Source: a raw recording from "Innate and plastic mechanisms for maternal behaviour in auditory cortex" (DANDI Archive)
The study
Pup mice away from the nest emit ultrasonic distress calls, and virgin females can learn to retrieve them while co-housed with a mother and litter. The authors imaged calcium in excitatory or inhibitory neurons of female auditory cortex during tones, pup calls and calls morphed in tempo, to ask what is innate and what depends on experience and oxytocin.

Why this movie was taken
It is a baseline recording from pup-naive virgin female NV106 (C57BL/6), before co-housing, for comparison with later sessions. Two-photon imaging in vivo of inhibitory neurons; a cell brightens as calcium rises with firing. The indicator is not named. Pup calls with changed inter-syllable intervals were played; the session name suggests call 71b, listed as a prototype, but sound times are not stored. One grey panel, about 3.9 frames per s, 232 frames, 0 to 59.14 s, cut from raw frames 1191-1424 of 2020. Running mean of 3 frames (0.8 s), light smoothing, fixed contrast, enlarged 1.5-fold; no motion or bleaching correction. Brief events are blurred and tissue movement can mimic brightness changes. Scale not recorded; the view may be rotated or mirrored. The excerpt was not chosen for its content and may be uneventful.

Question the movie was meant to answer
Do inhibitory neurons in a pup-naive female change their calcium signal while tempo-morphed calls are played, and if so, which cells and how often?

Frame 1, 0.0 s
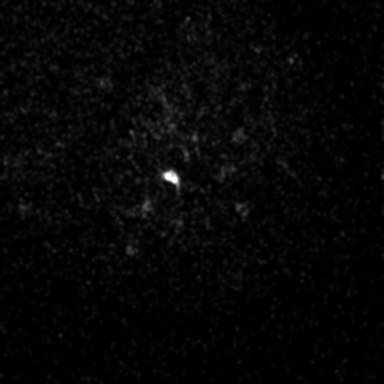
Inhibitory interneurons of the auditory cortex make local GABA synapses onto neighbouring excitatory cells and onto one another, and so set when and how strongly the network answers a sound. Thalamic and local excitatory inputs drive them; when they spike, voltage-gated channels admit calcium, which the indicator reports as a brighter soma lasting longer than the spikes themselves. In other cortical work, inhibitory classes differ in sound tuning and timing, so they could help select the syllable tempo of pup calls. This baseline asks which of these cells respond to tempo-morphed calls before the female has lived with pups.

At the start, the network looks mostly quiet. Only a few somata rise faintly above the neuropil, as expected for a sparse population at low calcium; one, below and to the side of the brightest cell, looks like a dim ring, probably because its indicator is kept out of the nucleus. The brightest cell has a compact soma tapering into a short process, probably a proximal dendrite. Its signal could mean sustained firing, but also heavy indicator expression or an unhealthy, calcium-loaded cell with a filled nucleus. One frame cannot separate these; fluctuation over time would favour activity. No sound response can be assigned yet.

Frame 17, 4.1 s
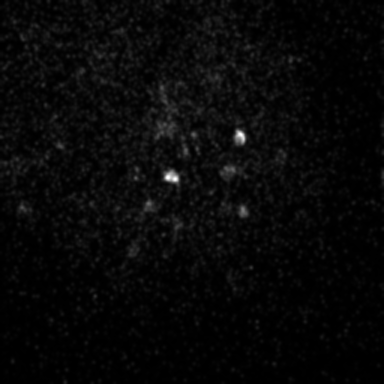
One interneuron, up and to the side of the persistently bright cell, has entered an active period. Its soma was barely visible at the start, showed a dim rim by about 1 s, then brightened steeply from about 2.3 s and by 4.1 s is some five times above its start. A rise built over seconds and then held suggests repeated spiking, with calcium entering faster than pumps and buffers clear it, rather than one isolated spike. Its darker centre during the rise fits indicator kept out of the nucleus, as in a healthy cell.

It does not rise quite alone. Between about 2 and 4 s the larger dim cell below it and the next one down both double, though they stay faint, and the diffuse signal from processes across the field gains about a third. A weak shared input could do this, with the first cell answering most strongly.

Around 2 s the persistently bright cell briefly lost its process and changed outline, so the tissue shifted; but its process then returned while its own signal stayed about a quarter below the start, so a modest calcium fall there is possible. Without sound times, the rise could be call-evoked or spontaneous.

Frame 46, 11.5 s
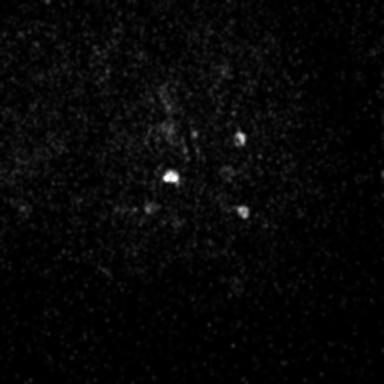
The interneurons now fluctuate on staggered schedules rather than rising as a group. The cell that became active earlier relaxes to about half by 6.7 s, climbs almost back to its first peak by 9.7 s, then falls again within a second and ends well above its start. Calcium is probably being cleared between separate bouts of spiking.

The larger, dim cell below it shows a ring-like soma until 6.7 s, then fades, returns briefly near 9.7 s and fades again. The next cell below makes a modest rise to about 6 s, loses nearly half of it by 9.2 s, then climbs steeply to 11.5 s around a darker centre, the start of a larger calcium rise with the nucleus still excluding indicator. The cell below the persistently bright one doubles between about 5 and 9 s and then returns to its earlier level.

The persistently bright cell is not constant: it is dimmest from about 5 to 7 s, recovers near 8.7 s, dips near 10.5 s and recovers again by 11.5 s. Its outline shifts too, so focus may explain part of this, but calcium could also vary. Meanwhile the diffuse signal across the field slowly declines, which gives no sign of a new shared input here.

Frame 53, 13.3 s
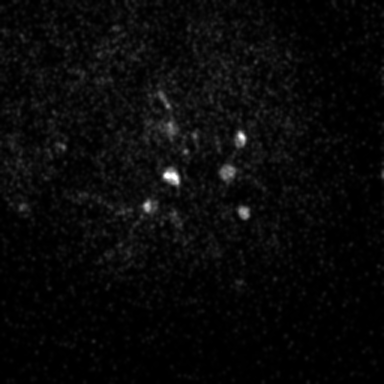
The network now enters a shared rise, the clearest hint so far of common drive. From about 12.3 s the diffuse signal from fine processes brightens across the whole field, about ten seconds after its last, weaker rise. In visual cortex such neuropil signal reports pooled activity of many axons and dendrites and is coherent over long distances (PMC5519560), so a wide input is probably arriving.

The lowest cell of the group leads: its soma keeps climbing from 11.5 s to its highest level yet at 12.8 s, then loses about a quarter by 13.3 s. The larger cell that had faded returns as a faint ring by 12.3 s and climbs to about four times its starting level at 13.3 s. The cell below the persistently bright one starts almost with it and has more than doubled. The first active cell gains a little. Rises this steep probably reflect bursts of spikes, although frame averaging blurs their onsets.

A thin process above the bright cell also sharpens, so a small focus shift may contribute. Common input, perhaps from a call, is the simpler reading, but without sound times arousal or movement of the animal could recruit the same cells.

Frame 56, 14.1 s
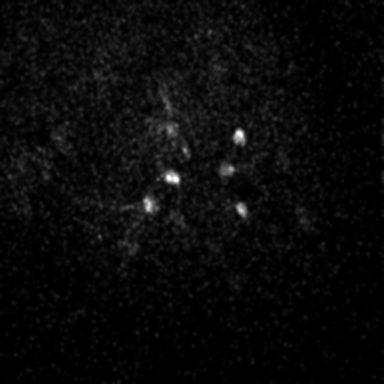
The shared rise broadens. The first active cell, already bright, climbs by about a third from 13.3 to 14.1 s, and the diffuse signal of processes reaches about three quarters above its level at 10 to 11 s. The interneuron below the persistently bright cell brightens to about 13.8 s, then slightly loses its peak by 14.1 s as the signal spreads more evenly along it. Two thin processes become visible beside it, one by 13.6 s and the other clearer by 14.1 s, probably its dendrites. Calcium could be entering them as back-propagating spikes or synaptic input open their channels, but they may simply have moved into focus.

The larger cell across from it stops rising and dims only slightly, keeping one brighter edge, and the lowest cell holds a high signal. So four cells are up together, each with its own time course, as expected if one input reaches cells with different thresholds and decay.

Several somata shift or change outline, the process above the bright cell fades as another segment appears, and the bright cell loses about a fifth of its signal, so the tissue is moving through the focal plane. That movement blurs the size of single-cell changes; it explains less well a diffuse rise that began earlier and covers the whole field.

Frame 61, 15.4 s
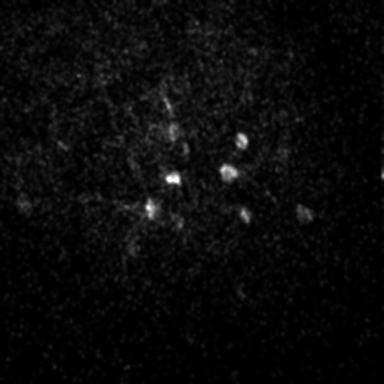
The first active interneuron reaches its strongest calcium signal yet, near 14.6 s, some six times its starting level, and then falls by more than a third by 15.4 s. The larger interneuron does the opposite: it dims slightly to 14.6 s, then doubles to a strong, rim-weighted signal at 15.4 s, which fits renewed spiking in a cell with indicator still excluded from its nucleus. The dip between its two climbs is shallow, so this may be one stepped rise rather than two.

The diffuse signal of processes stays at its highest level throughout, and the cell below the persistently bright one stays high, so the shared activation continues while its members peak at different times. Another interneuron, beyond the lowest cell and barely visible before, emerges by 14.6 s as a faint ring and strengthens to 15.4 s. The lowest cell eases.

Several cells shift together by 15.4 s, so a changing focal plane probably exaggerates this exchange between cells. The larger cell's climb starts before the clearest shift, which favours some real calcium entry. Sound, arousal or movement of the animal could each drive a period like this.

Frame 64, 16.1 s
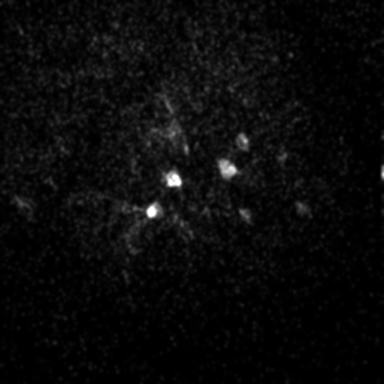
The interneuron below the persistently bright cell enters a stronger calcium rise, probably from another burst of spikes. Its soma climbs steadily from 15.4 s and holds a very bright core by 15.9 to 16.1 s, while processes on several sides become easier to follow. They look like its dendrites, where back-propagating spikes could also admit calcium.

The larger interneuron stays high, so its second rise now overlaps with this one, but the first active cell, the lowest cell and the faint cell beyond it all dim. The first active cell fades to a ring around a darker nucleus, consistent with calcium clearance. Such opposing changes argue against a uniform network response, but a tilting focal plane could also brighten one side and dim the other.

The persistently bright cell widens and briefly shows a small darker spot, possibly its nucleus. This slightly weakens the filled-nucleus idea, but its changing outline suggests a different optical section rather than new firing.

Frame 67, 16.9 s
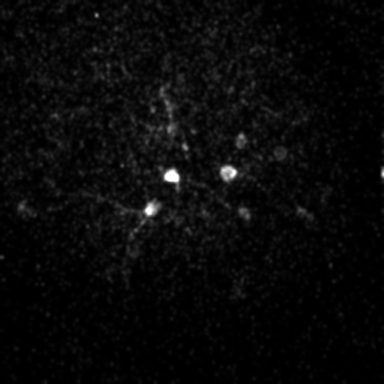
The larger interneuron and the cell below the persistently bright one both keep their calcium high, while the shared rise begins to subside around them: the diffuse signal of processes turns down after about 16.1 s. The larger soma peaks near 16.4 s and settles into a bright ring around a small dark centre, the clearest sign yet that its nucleus still excludes indicator. Continued spiking or slow calcium clearance could both sustain it.

In the lower cell, the very bright core changes shape after 16.4 s, yet the soma as a whole holds its signal within a few per cent, so it is not yet relaxing. Two of its long processes sharpen at the same time, one running sideways and one downward. Dendrites becoming clearer around a steady soma fits a shift of focus better than a fresh burst, so dendritic calcium entry remains unproven.

The persistently bright cell loses its dark spot by 16.4 s and regains its short process by 16.6 s, and is now clearly brighter than before the shift. Its more uniform soma is therefore probably another optical section, leaving the filled-nucleus question open. A faint disc-like soma also emerges beyond the first active cell, which itself stays dim.

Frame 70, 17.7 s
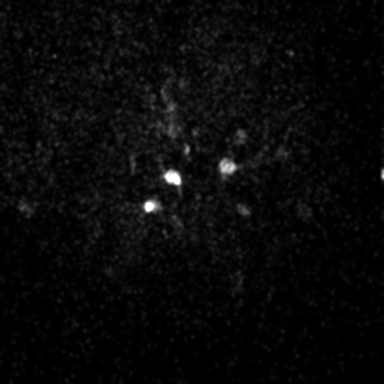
Neither of the two bright interneurons changes much, so their calcium is probably being held up by continued spiking or slow clearance while the diffuse signal of processes keeps declining. The larger cell's ring loses at most about a tenth from 16.9 to 17.7 s and stays far above its weak level at 14.6 s. At 17.4 s its soma looks stretched and doubled because averaging blends two positions, and it then settles nearer the first active cell, so that small loss may be optical.

The interneuron below the persistently bright cell keeps a bright, compact core and gains slightly, yet both of its long processes disappear by 17.7 s. Thin dendrites can clear calcium faster than somata, but a short process appears elsewhere and the bright cell elongates at the same time, so a change of focal plane is more likely.

The first active cell stays low and the lowest cell weakens further. The disc-like soma remains faintly visible. No interneuron shows a convincing new rise in this interval.

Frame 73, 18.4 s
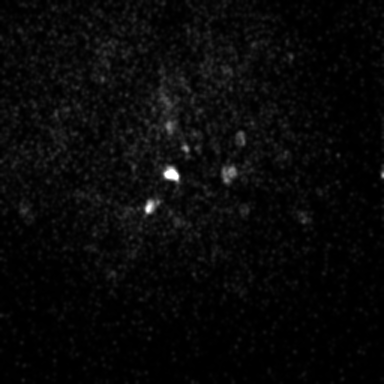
Both bright interneurons now lose signal abruptly, after holding it to about 17.9 s. The larger cell falls to a patchy ring at less than half its level by 18.4 s, and the cell below the persistently bright one narrows and loses nearly a third. Pumps and exchangers could be removing calcium faster than any remaining spikes admit it, and the diffuse signal of processes is also declining.

The speed and timing argue that much of the drop is optical. Both cells fall together within about half a second, during a tissue shift around 18.2 s: the larger soma moves and stretches, the first active cell becomes an elongated outline, and the bright cell loses its short process. How much calcium was really cleared cannot be separated here.

The lowest cell weakens too, and no other soma shows a convincing rise. The persistently bright cell has been brighter since the shift near 16 s and its centre now saturates at this fixed contrast, so changes in its firing would be partly hidden from here on.

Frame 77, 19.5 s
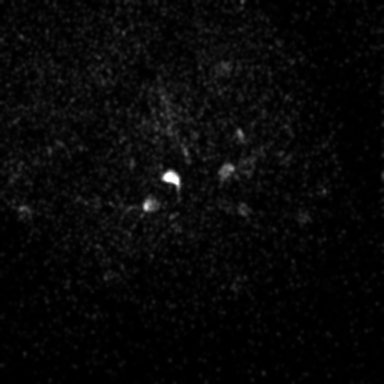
The interneuron below the persistently bright cell probably continues to clear calcium after its burst. Its compact core weakens by 18.9 s, and by 19.5 s the soma is a broader, dimmer disc with one bright edge. Its sideways process reappears at the same time, and the bright cell regains its short process, so the tissue has probably moved back toward a section like that near 16.9 s. Seeing the process again without a strong soma supports a real calcium fall, although the match between sections is imperfect.

The larger interneuron also fades to a dim disc by 18.9 s, then brightens slightly along one edge, too little to call renewed firing. The first active cell shrinks to a narrow streak and the small spot above the bright cell vanishes, probably because both are leaving focus. The lowest cell becomes only slightly clearer. With no convincing new rise, this looks like a quieter stretch between bursts, with no call response evident.

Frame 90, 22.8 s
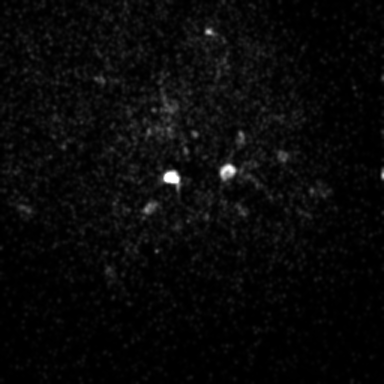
The larger interneuron begins another calcium rise, and this time several fainter cells come up with it. Its soma stays dim until about 21.0 s, then more than doubles to a bright ring around a darker nucleus by 22.8 s, probably through repeated spiking. The disc-like soma beyond the first active cell climbs steadily over the same seconds, a faint soma farther out on that side appears, another emerges far below the bright cell from about 20 s, and a small, distant spot brightens steeply after 22 s, too compact to identify as a soma. Shared input could recruit this set.

The persistently bright cell keeps nearly the same outline and short process and the tissue hardly moves sideways, which favours real calcium in the larger cell. But many distant structures emerging slowly together could also mean that a new depth is drifting into focus, so the group reading is only tentative. A thin process, probably a dendrite, appears beside the active soma from 21.8 s.

The interneuron below the bright cell does the reverse: it recovers by about a quarter to 20.5 s, with its fine processes visible, then loses half its signal by 22.8 s, consistent with calcium clearance. Different input or class could explain the opposition.

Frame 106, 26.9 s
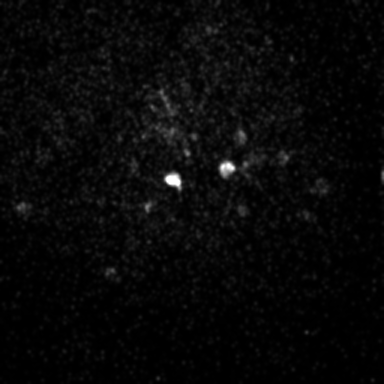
The larger interneuron turns its rise into a sustained plateau, its longest well-isolated active period so far, and the disc-like soma beyond the first active cell shares it. The larger soma stays bright for about four seconds, mostly with a darker patch that is probably the nucleus, so repeated spiking or slow clearance is balancing calcium removal. The disc-like soma brightens to a compact cell near 23.8 s and stays well above its earlier level, and the faint somata farther out and far below the bright cell also remain visible. The diffuse signal of processes makes a small peak near 23.2 s. Together these fit weak shared drive, though a slow focal drift that keeps deeper or shallower cells in view would look similar.

The thin process beside the larger soma returns along a similar path from 24.8 to 26.1 s, which supports its being this cell's dendrite, but its visibility does not track somatic brightness closely enough to show dendritic calcium entry.

Near 24.1 s, the first active cell and the cell below the persistently bright one brighten briefly. The larger soma dims then and a differently angled process appears, so a focal shift explains this part better. The cell below then shrinks to a weak spot, and the distant compact spot fades without revealing a soma.

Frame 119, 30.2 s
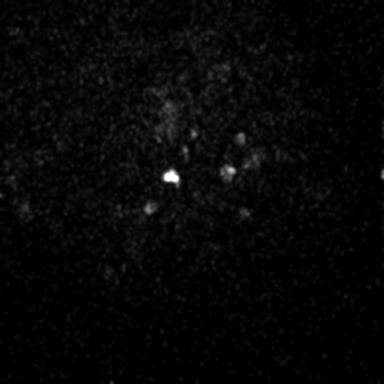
The larger interneuron comes out of its plateau, probably because its spiking slows and calcium removal overtakes entry. Its soma loses nearly half its signal by 28.7 s, most of it within the first second, then lingers as an uneven disc with one brighter edge at 30.2 s. Most of the fall comes while the persistently bright cell keeps much the same outline and short process, so true calcium decay is likely. A fast first fall with a slow tail fits clearance, perhaps prolonged by a few remaining spikes.

The disc-like soma beyond the first active cell fades over the same period, a little later, dropping to about a third between 27.6 and 28.7 s, and the faint somata farther out weaken too. Cells that rose with the larger one therefore also leave with it, as expected if they share input; a focal plane drifting away from all of them remains possible.

The cell below the bright one recovers modestly, its weak spot becoming a fuller soma from about 29.2 s. This could be slight renewed firing, but a diffuse patch also strengthens beside the larger cell and the bright cell's outline changes by 30.2 s, so a new optical section may explain it. The first active cell stays weak.

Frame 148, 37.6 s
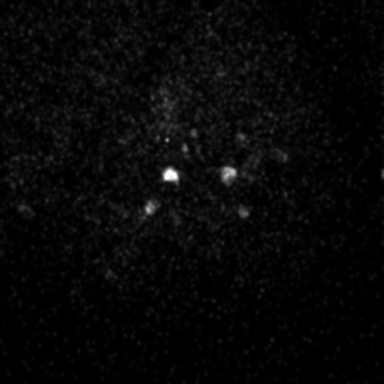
The larger interneuron enters a fourth calcium rise, smaller than its third, as part of another shared rise. After a small bump near 31.2 s, seen also in the first active cell and the cell below the persistently bright one, its soma is a dim disc again by 32.8 s. It then brightens to a ring around a darker nucleus, peaks near 35 s and eases by 37.6 s; renewed spiking probably drives this. The disc-like soma beyond the first active cell climbs with it from about 33 s, tripling by 35.1 s, and the diffuse signal of processes gains about a quarter by 34.4 s. The lower cell is still weak at 34.3 s, then more than doubles by 35.3 s and partly fades.

This joint onset comes about ten seconds after the small diffuse peak near 23 s and about twenty after the strong rise that began near 12.3 s. Such even spacing suggests a repeated event such as a sound trial, although sound times are missing.

Focus also changes: fine processes appear around both cells, and the first active and lowest cells become thin rings at 33.8 s, probably sections through their middles. The bright cell dims slightly as the others rise, so a uniform gain in focus cannot explain the larger cell's rise.

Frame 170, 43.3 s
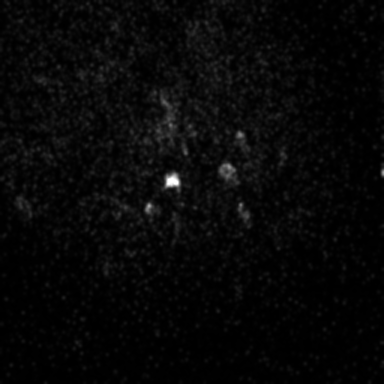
The larger interneuron comes down from its fourth calcium rise and then starts another. Its soma dims from 37.6 s to a weak ring around a darker nucleus by about 40.2 s, less than half its earlier signal, while the persistently bright cell stays strong and keeps its short process, so much of the fall is probably real. The cell below the bright one also fades somewhat.

From about 40.5 s the larger soma climbs again and by 42.0 s has more than doubled. The first active cell, rising gradually since about 39.4 s, reaches about three times its low level by 42 s, and the cell below gains modestly. The first active cell's slow climb started before the bright cell filled out, which favours renewed spiking in at least these two cells, with shared input possible. The bright cell also looks fuller near 42.2 s, so focus may add to the size.

Between 42.5 and 43.3 s all of them dim together, including the bright cell, which narrows while the lowest cell looks stretched. The tissue has clearly moved, so this fall is probably optical and says little about calcium.

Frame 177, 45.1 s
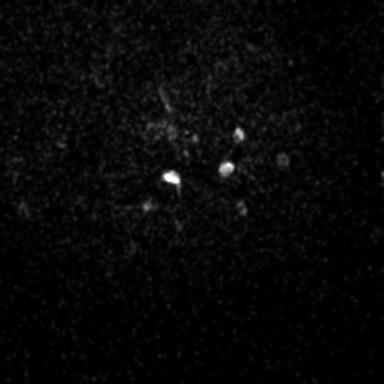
The larger interneuron resumes its rise, and two neighbours climb with it, probably as all return to repeated spiking. The larger soma doubles between 43.3 and 44.3 s and then holds a plateau to 45.1 s. The disc-like soma beyond the first active cell also doubles by 44 s, and the first active cell gains more gradually, to nearly three times its level at 43.3 s. The earliest step coincides with the tissue settling after its shift, so it is partly optical. From about 43.8 s the persistently bright cell keeps its outline and process, making the first active cell's later growth better evidence of calcium entry.

This joint onset falls close to ten seconds after the one near 33 s, in line with the earlier spacing, which again suggests a repeated drive such as sound trials. The diffuse signal of processes rises only slightly this time, so the case here rests on the cells.

A thin dendrite-like process attached to the larger soma shows until 44.0 s, then fades as the soma stays bright, so focus still drifts slightly. The cell below the bright one brightens only briefly and then dims, and the lowest cell fades, so not every interneuron joins.

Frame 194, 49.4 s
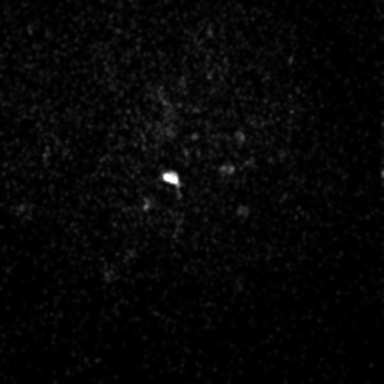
The active interneurons come down from their overlapping rises, probably as spiking slows and calcium removal takes over. The first active cell falls sooner: it peaks near 45.4 s, is still bright at 45.8 s, loses most of its signal by 47.1 s and ends as a faint disc. The larger cell declines more gradually, showing a ring around a darker nucleus by 47.9 s and only a weak, uneven soma by 49.4 s. A few remaining spikes or a heavier calcium load could slow its decay. The disc-like soma beyond the first active cell fades alongside the larger one, at a similar gradual pace, so these two again behave as partners.

The persistently bright cell dims and changes outline slightly around 46 to 48 s, but by 49.4 s its shape, process and signal closely match those at 45.1 s, so most of the neighbours' fall is probably real.

The cell below holds a modest signal while the larger one falls, then shrinks to a small spot, so it does not simply follow its neighbour. Shared drive to the declining cells remains likely from their joint onset, but each clears its calcium at its own rate.

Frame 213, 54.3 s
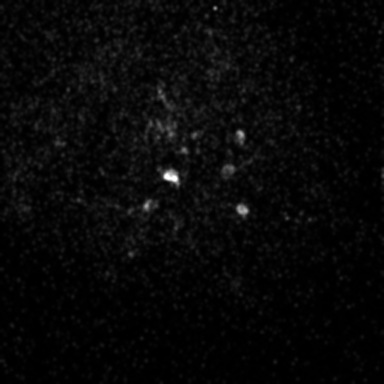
The lowest interneuron enters its clearest calcium rise since its peak near 12.8 s, probably through repeated spiking. Its soma gains signal gradually from about 50.5 s, is a distinct disc by 52.7 s and, after a pause near 53.3 s, is brightest at 54.3 s. The larger interneuron meanwhile fades until 52.7 s, so the two cells are not driven alike.

From about 53.3 s a shared rise begins. The first active cell triples by 54.3 s, the larger one returns as a dim ring around its nucleus, the cell below the persistently bright one strengthens modestly, the lowest cell takes its second step, and the diffuse signal of processes brightens across the field. It starts about ten seconds after the last joint onset, which favours common input, perhaps a sound trial, over chance. Processes nearby sharpen too, so focus may add to it; the lowest cell's earlier, slower rise is independent of this event.

The persistently bright cell dims by 52.7 to 53.5 s, then partly recovers. It keeps its process, so calcium may have fallen, but its changing internal pattern fits a different optical section equally well.

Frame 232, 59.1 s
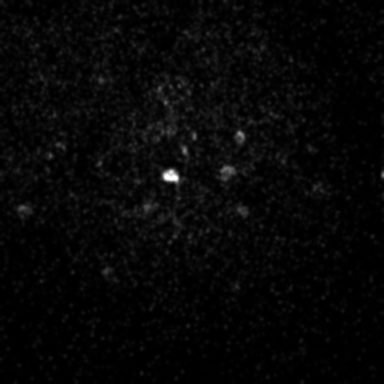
The lowest interneuron comes down from its rise, probably as spiking stops and calcium is cleared. Its soma stays bright to about 55.3 s, loses over a third by 56.3 s, pauses on a shoulder to about 58 s and ends as a faint disc. The larger interneuron gains slightly over the same period and the first active cell holds a moderate signal, dipping to a ring near 57.5 s and recovering by 58.4 s, so a general loss of focus explains the fade poorly. The cell below the persistently bright one had already weakened by 55.0 s, and the diffuse signal of processes also decays, so the shared rise near 54 s was brief while its members fell at different rates.

The persistently bright cell drops by about a quarter and stays low from 55 to about 57.4 s, then recovers quickly. It is not saturated then, but its outline changes, leaving calcium and focus inseparable. A distant soma slowly emerges, too weakly to call active.

Over the minute, a few interneurons in this naive female repeatedly rose and fell, each with its own size and decay, and shared onsets recurred about every ten seconds, clearest near 2, 12, 33 and 53 s. Sound trials are the likeliest cause, but showing it needs the missing sound times.

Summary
Inhibitory interneurons of auditory cortex turn thalamic and local input into GABA release that shapes when neighbouring cells fire; their spikes admit calcium, which pumps then clear over seconds. Here a sparse few cycled through this, partly on their own and partly together. The first active cell peaked near 4, 10 and, most strongly, 14.6 s, then again near 45 and 55 s. The larger interneuron rose in a stepped climb from 12.3 to 16.4 s, held a four-second plateau from about 22.5 s, and peaked again near 35, 42 and 44 s; a disc-like soma beyond the first active cell followed it closely. The cell below the persistently bright one was strongest from 14 to 18 s and modest near 35 s. The lowest cell peaked near 12.8 and 54 to 55 s, with a smaller rise near 6 s. From about 12.3 s nearly all of them, and the diffuse signal of fine processes across the whole field, rose within a few seconds; the diffuse signal gained about 80%. Weaker shared onsets recurred roughly every ten seconds. Focus shifts, clearest around 14 to 19 s, make the exact size of several rises uncertain. The persistently bright cell was not constant: it varied about twofold, with focus changing too, and its core saturated for much of the time after 16 s.

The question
The movie answers this partly. Inhibitory neurons in this naive female do change their calcium signal. The best case is the larger interneuron, dim at 19.5 s, bright by 22.8 s and dim again by 30.2 s while the persistently bright cell kept much the same form. It rose about five times in a minute, the first active cell about five or six times, and the lowest and the cell below the bright one two or three times each; these counts are approximate. A link to sound trials is likely but not shown. The diffuse signal steps up just after about 2, 12.3, 32.8 and 53.2 s, weakly or not at all near 22.5 and 43.0 s, where the larger cell is nonetheless rising or high. In two other baseline recordings from this mouse the same signal rises five times each at the same spacing, about 10.2 to 10.5 s, and at the same place on a 40-frame grid, which points to a fixed trial timer; recordings from three other mice do not show this clearly. Which call tempo, if any, mattered cannot be read without sound times.

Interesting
1. The ten-second recurrence is probably a response to repeated sounds, carried best by neuropil. In visual cortex, neuropil responses are more reliable than those of single somata and coherent across the field (PMC5519560). Movement or arousal locked to each sound is the main alternative; in auditory cortex arousal can raise or lower individual somatostatin cells (PMC10216262). I am fairly sure of the recurrence, less sure of its cause. Sound times, silent blocks, and pupil and running records would separate these.

2. Cells that join a shared onset still peak and decay separately, as near 13 to 16 s, and some opt out, while the larger cell and the disc-like soma rise and fall almost in step. They may belong to different classes or receive different input; a shared focal depth could also tie the pair together. Motion-corrected volumes, shuffled correlations and later parvalbumin, somatostatin and VIP staining would test it.

3. The persistently bright cell could be firing tonically, overexpressing indicator or calcium-loaded and unhealthy; indicator filling the nucleus is a known sign of impaired cells (PMC9699699). It dims by roughly a tenth in the seconds after each ten-second mark, which could be inhibition of a tonically firing cell or a small movement. I cannot choose. Lower gain, a calcium-independent reference dye and targeted electrical recording would help.

